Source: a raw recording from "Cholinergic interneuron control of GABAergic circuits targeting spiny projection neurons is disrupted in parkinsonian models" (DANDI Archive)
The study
Cholinergic interneurons release acetylcholine, which acts on GABAergic interneurons that regulate spiny projection neurons. The authors compare this circuit in healthy and parkinsonian mice.

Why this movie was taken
It is one of many repeated trials imaging electrically evoked acetylcholine release in control and model mice. It was not chosen for what it shows and may be uneventful. Tissue: 280 µm sagittal striatal slice from a male C57BL/6 Parkinson's-model mouse (keyword: dopamine depletion; mouse 2, slice 3, field 2, trial 1). Two-photon imaging (920 nm) of GRAB-ACh3.0, a membrane sensor that brightens when it binds extracellular acetylcholine. Left: fluorescence, fixed contrast. Right: dF/F against the 3 s before the pulse, -20% (black) to +150% (white). The field is a disc 50 µm across; black corners and central dot are unscanned. Pixels 0.13 µm before 3x enlargement. 206 frames, 0 to 10.53 s, about 0.05 s apart. One electrical pulse is logged at 4.95 s, from a bipolar electrode outside the field. Frames are smoothed over three time points, so onset is slightly blurred; fine flicker is photon noise; motion and bleaching are uncorrected. No structures are labelled.

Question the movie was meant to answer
Does the acetylcholine signal change around a single electrical pulse in this field and, if so, when, where, by how much and for how long?

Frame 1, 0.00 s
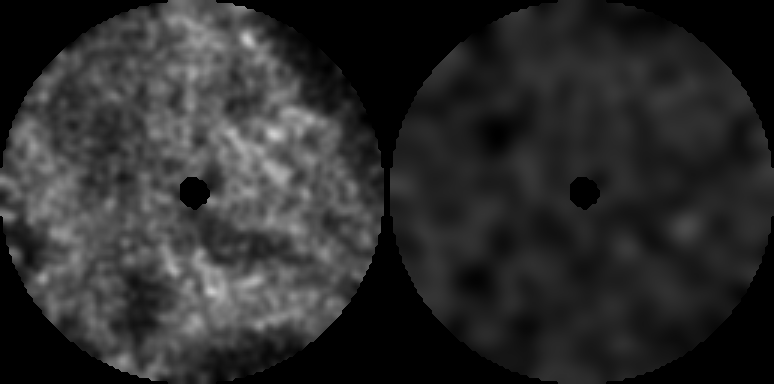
The field is striatal neuropil, where cholinergic interneurons, a small minority of striatal neurons, send out extremely dense axonal arbors. These cells fire spontaneously, and their varicosities release acetylcholine onto nicotinic receptors on GABAergic interneurons and dopamine axons and onto muscarinic receptors on spiny projection neurons. Acetylcholinesterase then clears it rapidly. Muscarinic autoreceptors restrain further release, and dopamine normally inhibits these interneurons through D2 receptors, a brake that dopamine depletion should weaken. The single pulse will probably excite cholinergic axons directly, testing how much transmitter they release and how long it lasts.

GRAB-ACh3.0, built on a muscarinic receptor scaffold, reports acetylcholine reaching the membranes that carry it. Those membranes form a fine, dense mesh of probably intermingled processes, broken by dim areas that may be cell bodies, fibre bundles or vessels excluding the sensor. This brightness mainly maps sensor abundance, so it does not locate release sites.

The tissue is at rest, nearly 5 s before the pulse. dF/F lies close to zero almost everywhere, with no coherent release event. The few low spots, including one in the close-up, fall in or near dim tissue, where few photons make the ratio unreliable. Tonic acetylcholine may still be present, because it would be absorbed into the baseline.

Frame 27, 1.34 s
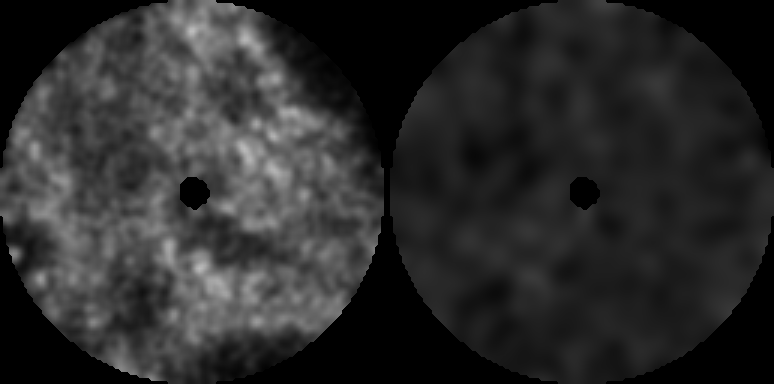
Extracellular acetylcholine around these membranes holds a steady resting level. dF/F stays close to zero across the neuropil, and its faint patches shift from moment to moment without persisting or spreading from a source. The low spots at 0.00 s soon fade, which supports the earlier reading of photon noise. Measured against the 3 s just before the pulse, the whole field starts about 3% high and sinks slowly and evenly. Sensor bleaching is the simplest cause, although a very slow fall in acetylcholine tone would look the same.

In other slice recordings, cholinergic interneurons fire spontaneously at a few spikes per second, so some release probably continues here. Unsynchronised release from many overlapping axons, cleared by acetylcholinesterase and read by a sensor slower than that clearance, would blend into a constant level. Silent local axons would look the same, so this stretch cannot show whether dopamine depletion has altered tonic release. It does show no spontaneous synchronous burst large enough to be mistaken for an evoked response.

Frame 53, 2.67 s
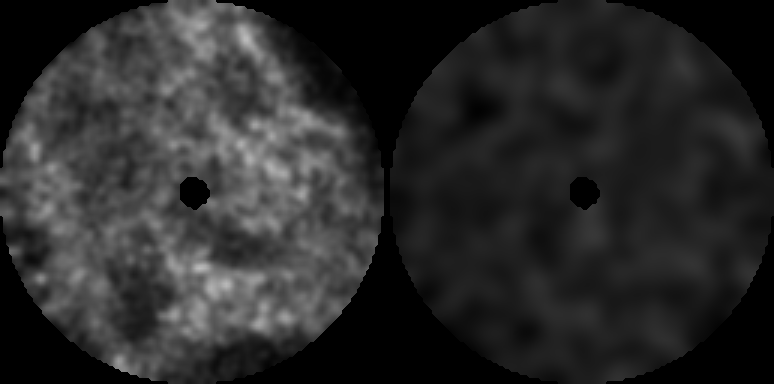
Acetylcholine around these membranes stays at its resting level, with neither a synchronous release event nor a shared dip like one that might follow a pause in local cholinergic firing. GRAB-ACh3.0 dF/F remains near zero across the neuropil. Its faint bright and dark patches, including the low spot now in the dimmer neuropil, move or vanish within a fraction of a second, so they are most likely photon noise rather than release at single varicosities. A small, brief local release could still be hidden in that noise.

From about 1.95 s the tissue is inside the reference window, so values near zero are now partly built in; what carries information is the lack of any coherent fluctuation. The sensor-poor gaps keep their shape and place, as expected of stable anatomy such as cell bodies, fibre bundles or vessels, and the tissue shows no obvious drift. A rise after the pulse would therefore be hard to blame on tissue movement, if this stability holds.

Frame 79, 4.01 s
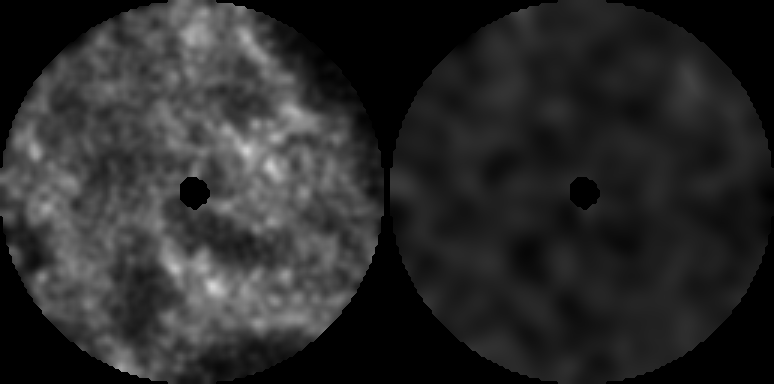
Acetylcholine around these membranes is still at its resting level about 0.9 s before the pulse. GRAB-ACh3.0 dF/F stays near zero throughout the neuropil, and its weak patches change place from moment to moment without growing or spreading, as photon noise would. The sensor-poor gaps also hold their positions, so the tissue remains stable.

The new point concerns the release machinery. In other striatal slices, cholinergic terminals release much less to a second stimulus that closely follows a first, partly because muscarinic autoreceptors restrain them. No synchronous release is visible here in the seconds before the pulse, so the terminals are probably not depressed by a recent shared burst. Ongoing tonic release could still hold them under partial autoreceptor restraint, and a flat baseline cannot reveal that.

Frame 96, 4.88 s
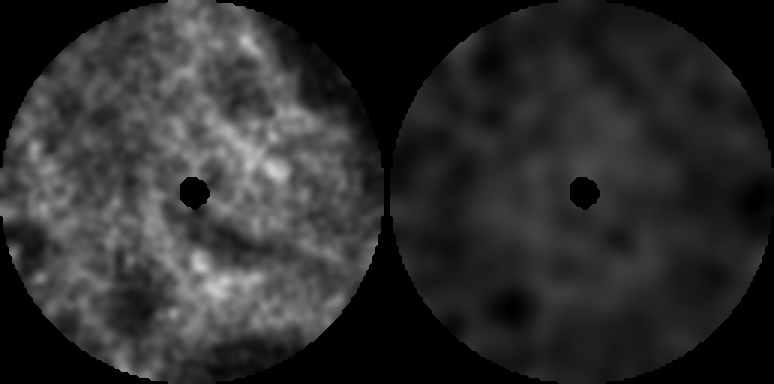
Acetylcholine stays at its resting level until at least 4.73 s, with GRAB-ACh3.0 dF/F still near zero and no shared event. At 4.88 s the sensor brightens by roughly 10-15% across the central neuropil, while the outer neuropil stays near baseline. This faint rise is broader and more coherent than the earlier flicker, so it may be the first trace of evoked release.

It precedes the logged 4.95 s pulse, but three-point smoothing mixes in the next scan, which probably spans the pulse. The terminals therefore need not have released early, although a small spontaneous release or noise cannot yet be excluded.

The central pattern need not mark a release source either: if the disc is scanned spirally inward, the centre would be read last and catch the rise first. A direct pulse-evoked volley in cholinergic axons should soon raise the signal across the surrounding neuropil too, whereas a noise fluctuation should vanish.

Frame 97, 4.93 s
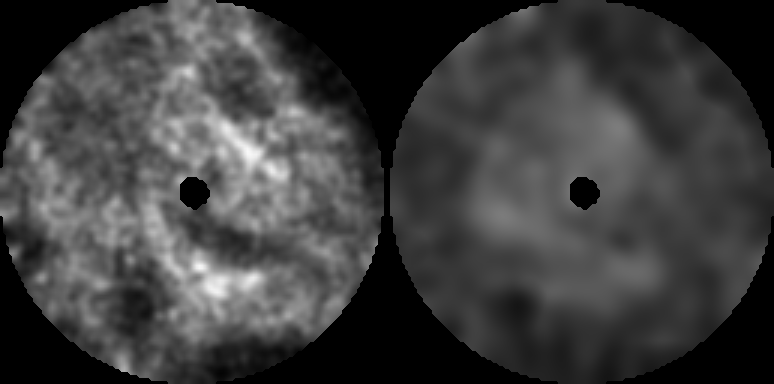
Cholinergic axons have most likely fired together and released acetylcholine into this neuropil. The rise suspected at 4.88 s has grown instead of vanishing, which argues against noise: GRAB-ACh3.0 dF/F is now roughly 35-50% across the central neuropil and perhaps 15-25% further out. The sensor mesh itself brightens, while the sensor-poor gaps hold their positions, so tissue movement is an unlikely cause.

The pulse probably depolarises axons directly, opening presynaptic calcium channels and triggering vesicle fusion at many varicosities within milliseconds. Overlapping release and diffusion would explain why the rise is broad and has no single hot spot.

The signal's rounded edge, close to concentric with the scan, crosses the neuropil without following an obvious anatomical border. Other fields in this study, parkinsonian and control, also brighten centre-first, which fits the pulse arriving partway through an inward scan better than acetylcholine spreading from the centre of each field. Smoothing still averages in pre-pulse scans, so this amplitude probably understates the response, and the apparent lead over 4.95 s does not show early release.

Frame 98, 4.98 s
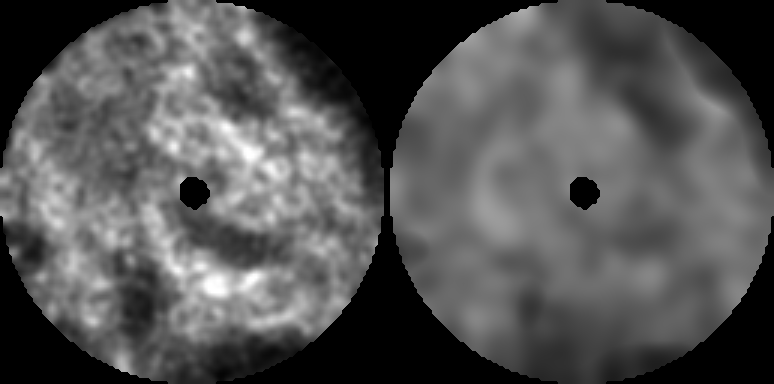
Evoked acetylcholine now reaches membranes across nearly the whole field, as expected if the pulse recruited many overlapping cholinergic axons at once. The outer neuropil, at about 15-25% dF/F one frame ago, has caught up to roughly 45-60%, while the central neuropil has gained less and sits near 55-65%, reaching perhaps 80% in an arc beside the centre. The rounded boundary has largely disappeared.

This supports the scan-timing explanation. Acetylcholine spreading outward from a central source would probably be too slow, and too quickly hydrolysed by acetylcholinesterase, to equalise some 20 µm of tissue in 0.05 s. More likely, varicosities throughout the neuropil released together, and GRAB-ACh3.0 is still binding what they released.

The sensor-poor areas respond less, probably because they hold few sensor-bearing membranes, so their low signal need not mean less acetylcholine. The arc could be denser release or uneven sensor response; one frame cannot tell. Smoothing may still understate the rise, so the peak is not yet established.

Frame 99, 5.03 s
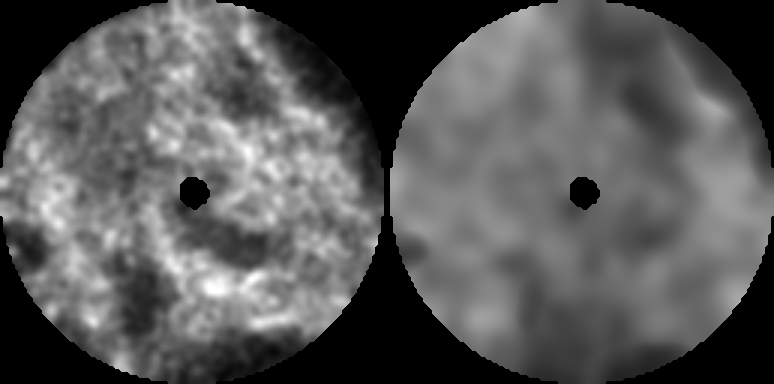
Evoked acetylcholine is probably near its peak on these membranes, with GRAB-ACh3.0 binding close to balance with unbinding. Typical dF/F across the sensor-bearing neuropil is about 57%. The outer neuropil still gains, from about 50% to 60%, with patches near 80%, while the central neuropil has levelled off or begun to slip, at about 55%. This centre-first plateau again fits scan timing: smoothing at the edge has only now shed its last pre-pulse scan, so the late gain there need not mean later release.

The arc beside the centre has faded toward its surroundings, so it was probably noise rather than a stable site of denser release. A strip bordering a sensor-poor area stays bright in both frames; this could be stronger local release or a ratio inflated by low baseline fluorescence. Some dim areas respond at less than half the typical size, as weak sensor expression would allow.

One pulse probably triggers only a brief volley, after which acetylcholinesterase removes free transmitter within milliseconds. A plateau lasting longer would then reflect slow sensor unbinding as well as remaining acetylcholine.

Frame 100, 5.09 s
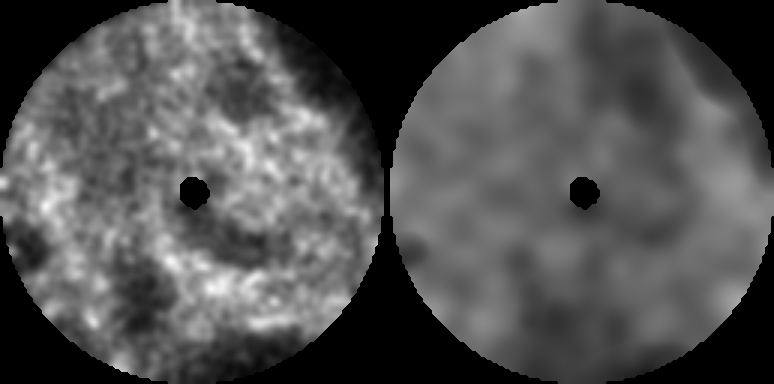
Clearance now appears to outpace release, so the evoked acetylcholine signal is turning from plateau to decline about 0.1 s after the pulse. Typical GRAB-ACh3.0 dF/F falls from about 57% to 48%, in the outer and central neuropil alike. The fall is shared over a wide area, unlike the local flicker, and smoothing now includes only post-pulse scans, so it supports the earlier reading that 5.03 s lay near the peak.

The cholinergic axons probably fired one brief volley, leaving acetylcholinesterase to hydrolyse the transmitter without further synchronous release to replace it. Free acetylcholine may already be much lower than the signal suggests, because the sensor must unbind before it dims.

The neuropil toward one edge still holds about 55-70%, while the narrow strip beside the sensor-poor area has dimmed a little. Stronger release, slower clearance or local baseline differences could explain the persistent patch. One step is too short to measure the decay rate.

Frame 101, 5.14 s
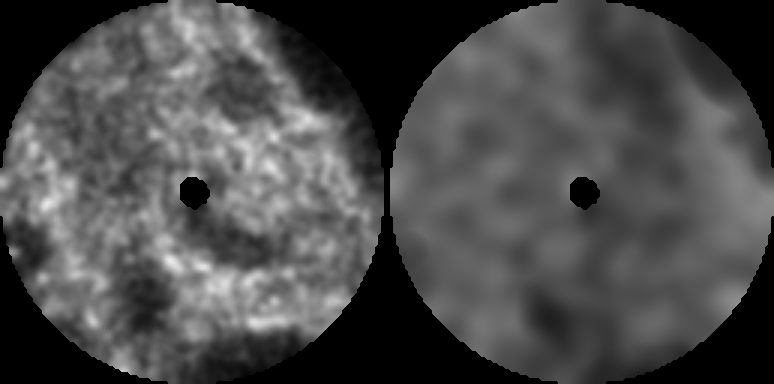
Acetylcholine is leaving the sensor across the whole neuropil, and this second shared step down makes the decline suspected at 5.09 s more secure. Typical GRAB-ACh3.0 dF/F falls from about 48% to 39%, still far above rest about 0.2 s after the pulse.

The loss is widespread, with no spreading front, as expected if acetylcholinesterase works throughout the tissue while transmitter also diffuses away. No second rise appears, so there is no sign here of a further large synchronous volley. The nicotinic drive onto GABAergic interneurons may already have ended, because sensor unbinding probably outlasts free transmitter.

The neuropil toward one edge still leads, at about 50-60%, but is dimming too. Its persistence across several frames makes pure flicker less likely, though stronger release and a local baseline difference remain possible. The new low spot lies in a sensor-poor area, where the ratio is unreliable.

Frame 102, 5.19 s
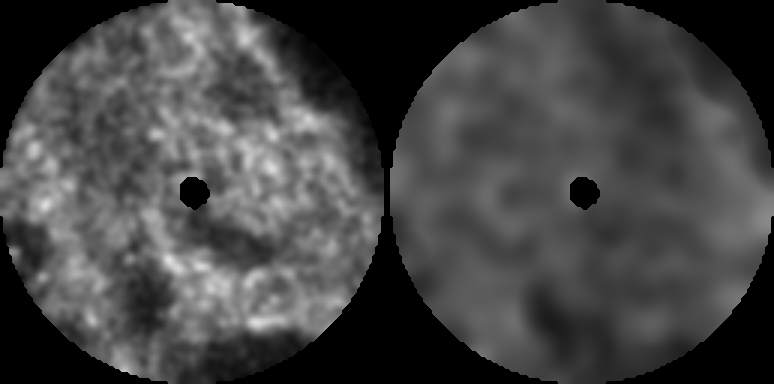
GRAB-ACh3.0 continues to lose acetylcholine across the neuropil, with typical dF/F down from about 39% to 31%, a little under three fifths of the level near 5.03 s. The drops are getting smaller, as expected if bound sensor empties in proportion to how much remains. Smoothing makes neighbouring frames overlap, so this is only a rough rate.

Sensor unbinding must slow this decline, but it probably does not set it alone. Control trials from this study, with the same sensor and imaging, fall to half more quickly, and in other striatal slices blocking acetylcholinesterase lengthens the GRAB-ACh3.0 decay after one pulse (PMC13449880). Enzyme activity, diffusion and any asynchronous release therefore remain part of the reading, and slower clearance after dopamine depletion is possible but untested here.

The neuropil toward one edge stays highest, near 40-50%, and its lead over the rest has grown in proportion. A larger response alone, or a ratio inflated by low baseline, would keep that proportion fixed, so acetylcholine may also linger longer there. The low spot in sensor-poor tissue persists, fitting weak or unreliable sensor signal there.

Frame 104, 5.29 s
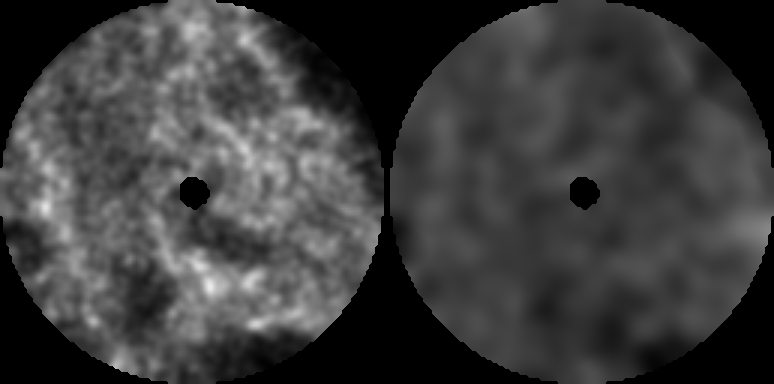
GRAB-ACh3.0 keeps emptying across the neuropil, its typical dF/F falling from about 31% to 21% over 0.1 s. The signal passed half its peak at about 5.22 s, 0.19 s after the peak, and some two fifths remains about 0.35 s after the pulse. Each step is now smaller, and the course so far fits a single decay with a time constant near 0.27 s. That supports proportional loss from sensor no longer being refilled by much synchronous release, although lingering acetylcholine or asynchronous release could still add to the tail.

The neuropil toward one edge still stands out, at about 30-35%, with a small spot at the margin near 45%. Its lead over the rest keeps growing in proportion, which suggests slower clearance or prolonged local release there rather than merely a larger start. The small spot itself is too close to the scan edge to separate from noise. The low spot in sensor-poor tissue has become shallower while its surroundings dim, as an unreliable ratio would.

The signal remains above rest, so any undershoot from a later pause in cholinergic firing cannot yet be judged.

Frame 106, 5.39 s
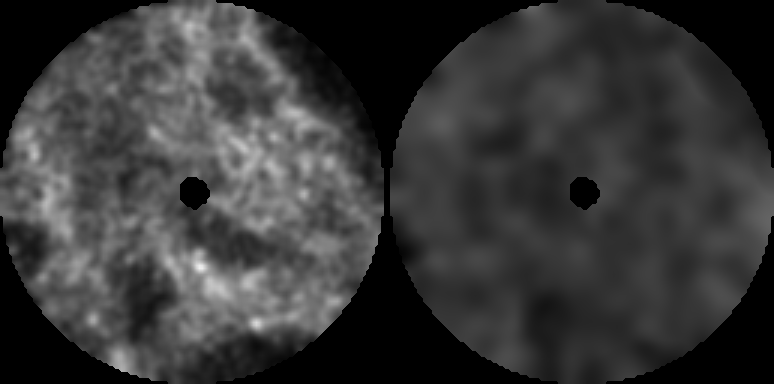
GRAB-ACh3.0 is still releasing its bound acetylcholine, and the neuropil is now well into the tail of the response. Typical dF/F falls from about 21% to 16% some 0.45 s after the pulse, leaving a little under a third of the peak. The decline is now slower in proportion than at the start, with a time constant over this step nearer 0.35 s, so a slower component may be emerging. Lingering acetylcholine, a little asynchronous release or the sensor's own unbinding could each supply it.

The neuropil toward one edge is still ahead, at about 23%, with its small marginal spot near 35%. Both decline with their surroundings, which argues against a separate release event, but they do so more slowly. Some dimmer neuropil beside the centre is already near 5-10%, but these low patches keep changing shape, so noise is as likely as faster local clearance.

Most of the neuropil remains above rest. A modest pause in cholinergic firing could already be under way beneath this tail; only a later dip below baseline would suggest one.

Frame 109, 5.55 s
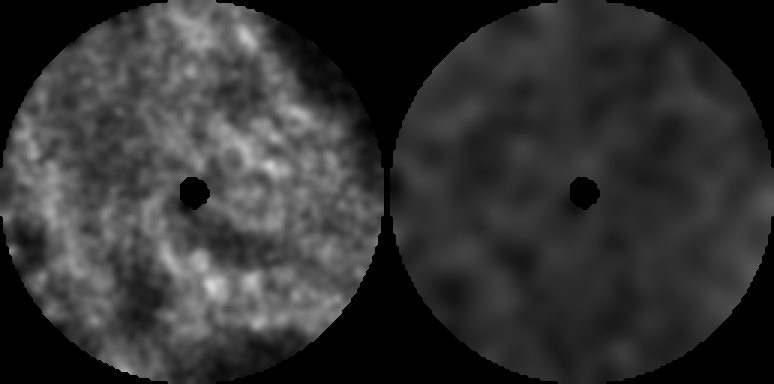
GRAB-ACh3.0 has given up most of the acetylcholine it bound, and the neuropil is approaching rest about 0.6 s after the pulse. Typical dF/F slips from about 16% to 10%, nearly a fifth of the peak. The early decay, continued unchanged, would have left only about 7-8%, so a slower component is now contributing. It has no second rise, which makes another synchronous volley unlikely; lingering acetylcholine, modest asynchronous release or slow sensor unbinding could sustain it.

The neuropil toward one edge is still about 18%, nearly twice the rest, and remains the one regional difference that outlasts the flicker. Other patches are mostly no larger than the flicker. New low spots beside the scan centre and in sensor-poor tissue are too small and local to indicate a shared pause in cholinergic firing. The tissue has not moved appreciably, so these differences are not made by drift. The broad signal has not fallen below baseline.

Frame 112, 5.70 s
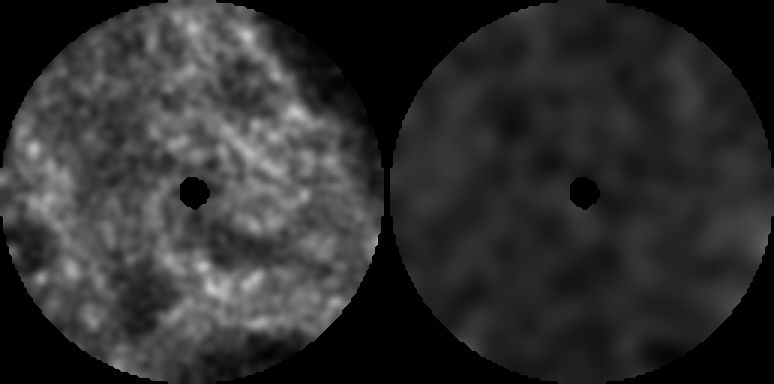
The acetylcholine response is nearly over about 0.75 s after the pulse, because GRAB-ACh3.0 has emptied close to its resting occupancy. Typical dF/F slips from about 10% to 5-6%, a tenth of the peak. The whole return is described better by a fast loss, with a time constant near 0.25 s, plus a small slower one, than by a single decay. The slow part is modest, so large asynchronous release remains unlikely, but some lingering release or slow clearance is possible.

Neuropil near one margin remains at perhaps 10-15%, while small patches beside the centre dip slightly below zero. These lows shift and change shape between scans, so they look like noise rather than local pauses in release. A shared undershoot is not visible. In other slices, one spike in a cholinergic interneuron can pause its neighbours for about 0.3 s (PMC7547109), and such a pause could already have passed under the sensor's tail.

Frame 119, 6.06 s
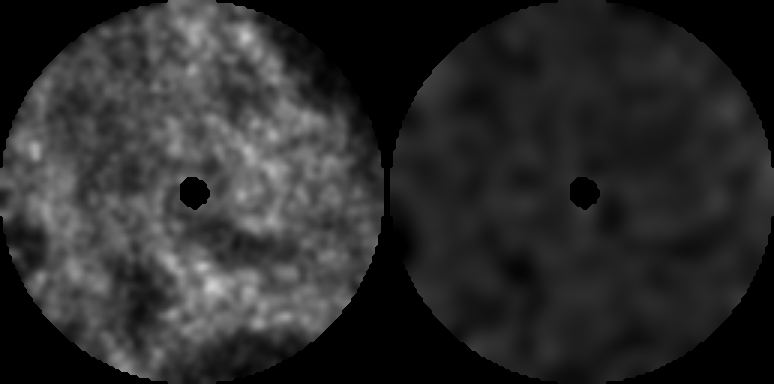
Acetylcholine on these membranes is back near its resting level roughly 1.1 s after the pulse, with only a trace of the response left. GRAB-ACh3.0 dF/F drifts from 5-6% to about 2%, some 4% of the peak, and the raised neuropil near one margin has sunk to about 6%. The early decay alone would leave about 1% by now. Because bleaching should by now have taken the field slightly below zero, the true remainder may be 3-4%, so a small slow component is still present.

The tissue does not dip below baseline as a whole. In other work, dopamine acting on D2 receptors promotes pauses in cholinergic firing, and pauses are lost after chronic nigrostriatal lesions (PMC12187130), so depletion could weaken one here; equally, a brief or partial pause could be hidden under this tail. The low spot at a sensor-poor gap near the opposite margin is no larger than that gap's usual flicker.

A resting signal does not mean the terminals have recovered: vesicle depletion or autoreceptor restraint could persist, and only a second pulse would test that.

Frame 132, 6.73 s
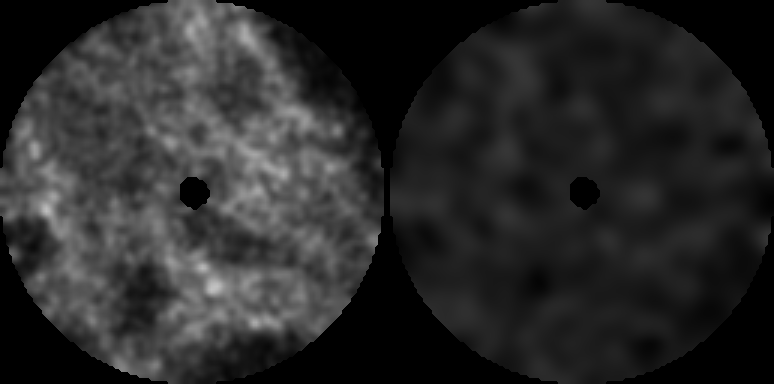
The last trace of evoked acetylcholine drains away between 1.1 and 1.8 s after the pulse, as GRAB-ACh3.0 dF/F slides smoothly from about 2% to zero with no second rise. This slow end of the tail, mixed with gradual bleaching, looks like the sensor and tissue finishing their clearance rather than a new release phase.

In other work, a single spike in one cholinergic interneuron can recruit inhibition that pauses its neighbours and is sometimes followed by rebound firing (PMC7547109). Neither a shared dip nor a synchronous rebound stands out here. The sensor's unbinding is fast enough that a deep pause lasting several tenths of a second might have shown by now, provided resting acetylcholine was high enough to lose and the tail did not fill the gap.

The low spot at the marginal sensor-poor gap comes and goes, and a new one in the neuropil beside the centre fades within a few scans, so both were probably noise.

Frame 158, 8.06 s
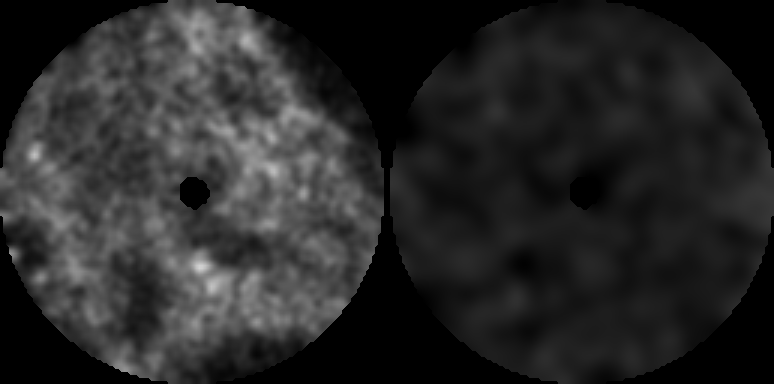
Acetylcholine on these membranes shows no further event from about 1.8 to 3.1 s after the pulse. GRAB-ACh3.0 dF/F sinks gradually from zero to about -2%, evenly across the field. That is no lower than the slow pre-pulse decline of about 0.5% per second would reach by now, so bleaching accounts for it without a loss of acetylcholine. A low spot in the neuropil at 7.19 s is gone by 7.40 s, and the dip now beside the scan centre is no larger than such flicker, so neither points to a local loss of transmitter.

This longer quiet stretch tests for slower feedback. Muscarinic autoreceptors act through G proteins, and in other work can restrain cholinergic firing (PMC4801847). A strong, lasting fall in tonic release might have produced a sustained dip beneath the bleaching trend, and none is clear. Earlier work reports that dopamine depletion weakens M4 autoreceptor control of these cells' calcium channels (cited in PMC7380940), so a weak brake would fit here. Low resting acetylcholine, which leaves the sensor little signal to lose, would fit as well.

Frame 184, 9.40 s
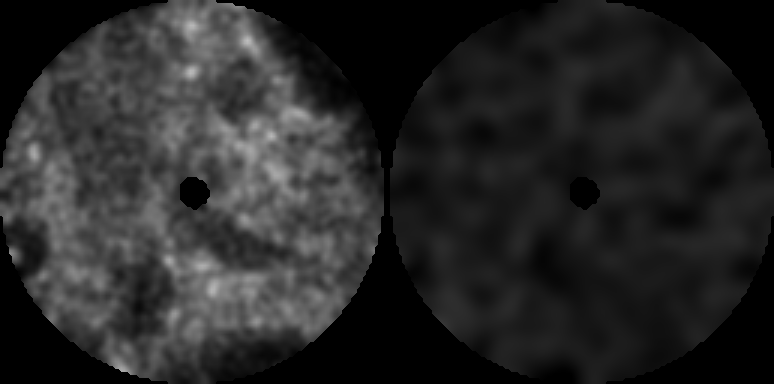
Acetylcholine on these membranes stays at about its resting level from 3.1 to 4.5 s after the pulse, and the tissue shows no further synchronous release. GRAB-ACh3.0 dF/F sinks a little further, from about -2% to -3%. Its small lows, beside the scan centre and in the neuropil, keep changing place, as noise would.

The sag deepens steadily and does not recover, close to the slope seen before the pulse. A pause in cholinergic firing should end and let acetylcholine return, so slow bleaching is the simpler explanation, although a small lasting fall in tone cannot be excluded.

Other work disagrees about what dopamine loss does to cholinergic interneurons: some finds increased activity (PMC5897332), while a 6-hydroxydopamine study finds slower, less regular firing (PMC7380940). Here the evoked volley remains the only clear field-wide event so far, so depletion did not produce large spontaneous bursts in this trial. One short recording without a control cannot test the idea further.

